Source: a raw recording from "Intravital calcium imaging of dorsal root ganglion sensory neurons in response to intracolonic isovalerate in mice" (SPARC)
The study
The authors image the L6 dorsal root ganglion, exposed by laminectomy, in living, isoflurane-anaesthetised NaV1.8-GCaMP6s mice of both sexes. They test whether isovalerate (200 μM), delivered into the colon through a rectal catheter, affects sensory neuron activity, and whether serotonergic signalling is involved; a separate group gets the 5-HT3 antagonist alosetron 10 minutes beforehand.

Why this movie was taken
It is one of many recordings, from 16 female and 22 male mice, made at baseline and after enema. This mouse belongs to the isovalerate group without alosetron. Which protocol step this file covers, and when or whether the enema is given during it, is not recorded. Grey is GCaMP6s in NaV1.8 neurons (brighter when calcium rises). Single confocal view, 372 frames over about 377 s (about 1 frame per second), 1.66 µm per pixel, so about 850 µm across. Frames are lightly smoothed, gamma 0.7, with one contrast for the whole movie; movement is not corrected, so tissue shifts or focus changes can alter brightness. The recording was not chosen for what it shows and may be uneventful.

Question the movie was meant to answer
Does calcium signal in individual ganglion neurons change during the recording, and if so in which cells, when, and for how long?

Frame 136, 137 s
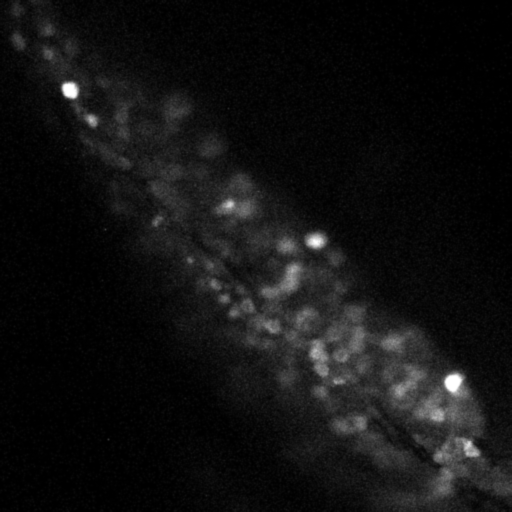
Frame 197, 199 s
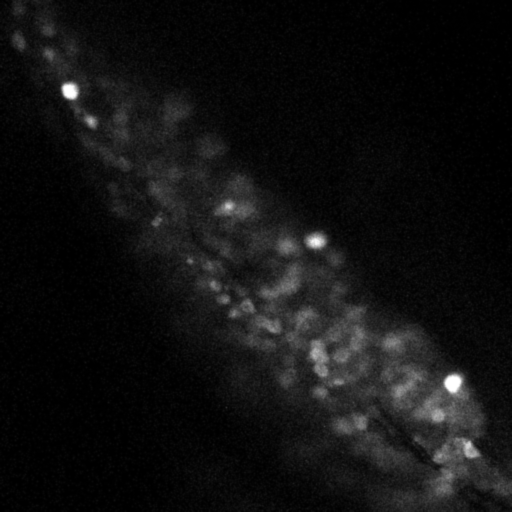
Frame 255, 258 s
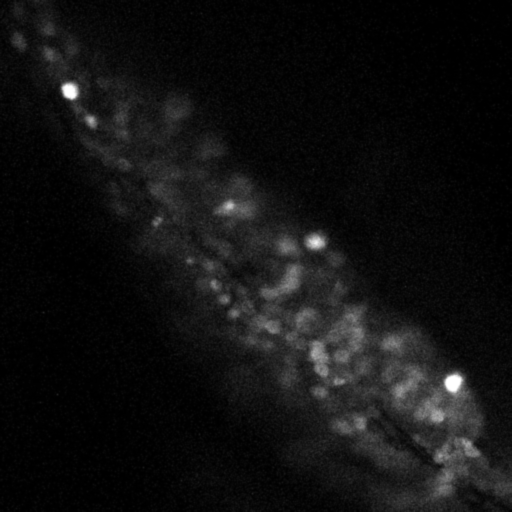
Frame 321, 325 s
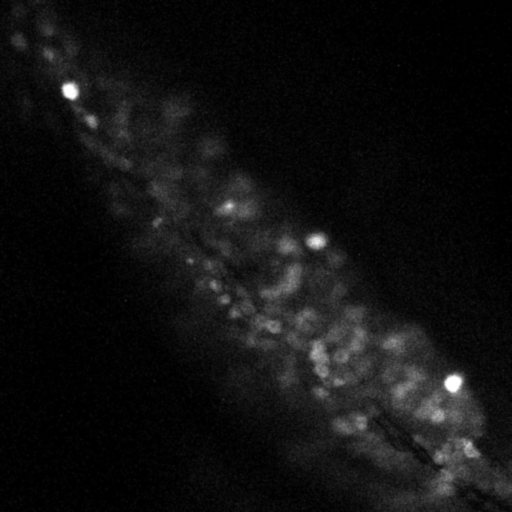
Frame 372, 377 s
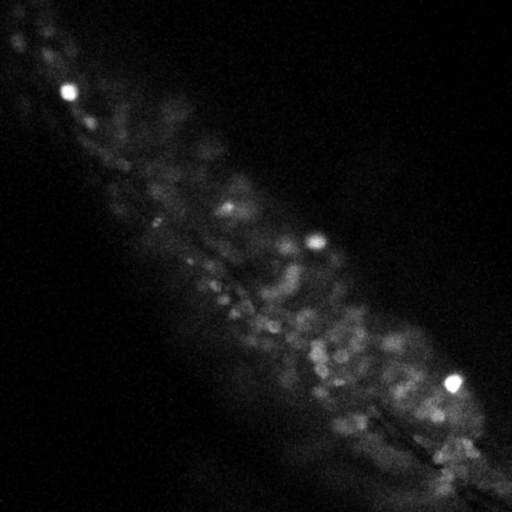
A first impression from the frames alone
Two loose volleys of activity (about 258-268 s and 280-288 s) in a recording otherwise read as asynchronous. The notes call the bursts unclustered, but their own event times bunch here. The curved pair's outer soma and the large cluster-top soma rise at 258 s, the wide-end neuron at 260 s, the large soma near the wide end at 261 s, and the touching pair at 267 s. After a lull come the lower pair cell (280 s), a wide-end neighbour and a cluster-edge cell (281 s), the wide-end neuron (282-286 s), the flank ring neuron (284 s) and the curved pair (288 s). The contact sheet at 269 s confirms the pair's rise. Inference: a weak shared drive, such as a visceral contraction, a change in anaesthetic depth, or an unrecorded stimulus, could bias several afferents within seconds without synchronising them. Chance bunching of about sixteen active cells is possible, and the cluster-top soma may overlap one member of the pair.

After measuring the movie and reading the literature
Real nerve-cell bursts, but bunching near chance
Nine of ten named sensory neurons in one mouse ganglion really do brighten between about 258 and 291 s (one of them only weakly), but the test for shared timing came out negative: counting all 18 cells found blindly, at most 5 start within 10 frames, which is what independently firing cells give.

The needed test, whether different cells start together more often than chance, came out against the claim, and it is a weak test. The second, comparison with enema time or gut and bladder pressure, cannot be run: neither is recorded.

The calcium rises themselves are real. I undid the display gamma, registered the frames, removed breathing-linked brightness and subtracted local background. Movement was under one pixel and no frames repeat. Nine of the ten cells the first reader names brighten, one only weakly; one could not be matched. Before-and-after maps show soma shapes, not the bright-dark pairs movement makes. The curved pair's outer soma rises at frame 255 (258 s), the wide-end neuron at 256, the touching pair at 264, the lower pair cell at 276, then four others by 280 and the curved pair at 283. Inactive tissue shows only its usual cycle.

Counting blindly over the field gave 18 cells, with at most five starting within 10 frames; randomly shifted trains gave five too (p=0.61; 0.06 to 0.61 across settings), and two thresholds put the busiest window elsewhere. A list completed by eye, which favours this window, gave p=0.10 to 0.27. A 34-frame window on that list fell below 0.05 at two thresholds of three, and event counts were slightly over-dispersed in several settings. An added five-cell volley would be caught about one time in six.

The test does see a strong volley. In this mouse's other recording 17 of 24 detected cells start around frames 71-105. Eleven of those 17 sites are silent in the present movie; five of the six active ones fire in frames 255-288. A continuous test peaks just there (p=0.015 to 0.03) but fades to 0.06 to 0.31 without the three most active cells. Cells outside that volley are over-represented here almost as much (5 of 21 onsets against 6 of 19), so specificity is not shown.

The data come from one optical plane, so overlap could tie touching somata together but not distant cells. Choosing the window from stills could itself create apparent bunching.

The best account is ordinary ongoing firing that bunches by chance. A weak shared drive is untested, and no cause is shown. Ongoing firing in anaesthetised ganglia is known (PMC11017743), as is synchrony after nerve injury (PMC9908980). The record gives no timing, and the probable source paper was reached only through a review. Nothing new is established.

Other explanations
1) Weak shared drive (gut or bladder contraction, lightening anaesthesia, unrecorded stimulus), about 22%. For: 17 Image1-volley sites are most co-active here (scan p=0.03 and 0.015); the breathing-like cycle shortens from about 10 to about 4 frames over the movie and stays at 6 or less from frame 275, which could fit lightening anaesthesia, though 1 Hz sampling may alias the true rate. Against: the shortening is gradual and continues to the end without more volleys; Image1 non-volley cells are over-represented here almost as much. Cannot be tested: no enema, pressure or anaesthesia log.
2) Local coupling or optical overlap of adjacent somata as an account of the whole window, about 5%. For: both pair members rise within about one frame at 264. Against: the lower cell fires alone at 276, and most participants are far apart.
3) Motion or focus artefact, about 3%. Against: persistent soma-shaped rises without a negative partner, surrounding tissue unchanged beyond its cycle.

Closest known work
Nearest: PMC11017743 (opened, passages read): ongoing calcium transients in single DRG neurons of anaesthetised GCaMP6s mice. Same kind of activity; differs in L4, inflammation model, and no synchrony analysis in the passages read. PMC9908980 (opened, passages): DRG neurons become synchronised after nerve injury in awake mice, not after sham; here no nerve injury is recorded and the mouse is anaesthetised. PMC6513768 (opened, passages): most mouse colorectal afferents lie in L6 DRG; ex vivo, evoked by distension. PMC13257258 (opened, passages): summary of the probable source study. PMC5739434 (not opened, abstract): bladder contractions and L6 afferent firing in the rat. Left as new: nothing established; only the untested lead that one ensemble is active again in a second recording.

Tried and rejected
First ROI detector had an array-shape bug, discarded. MAD-normalised step detector missed frequently active cells, replaced. Memory failure in a check, rerun as 13. Rejected: tissue-wide brightness bump as the cause; soma at (308,310) as the cluster-top responder, no clear rise. The ROI list in a check was built partly by eye from this window, so the blind list has priority, although the blind detector missed the neighbour cell at 277 and the lower pair cell at 264. Fixed-window p values in checks are not used as evidence for the volley because the window came from the same data. Data handling: the movie is a single confocal plane, not a projection, but out-of-focus somata can overlap (touching pair, cluster top); about 1 frame per second cannot order events within a second; smoothing blurs neighbours together. None of these makes distant cells rise together. The window itself was picked from 44 still frames and reader notes, so selection can produce apparent bunching. Not run: inverted-trace control for Image1; four movies unopened.

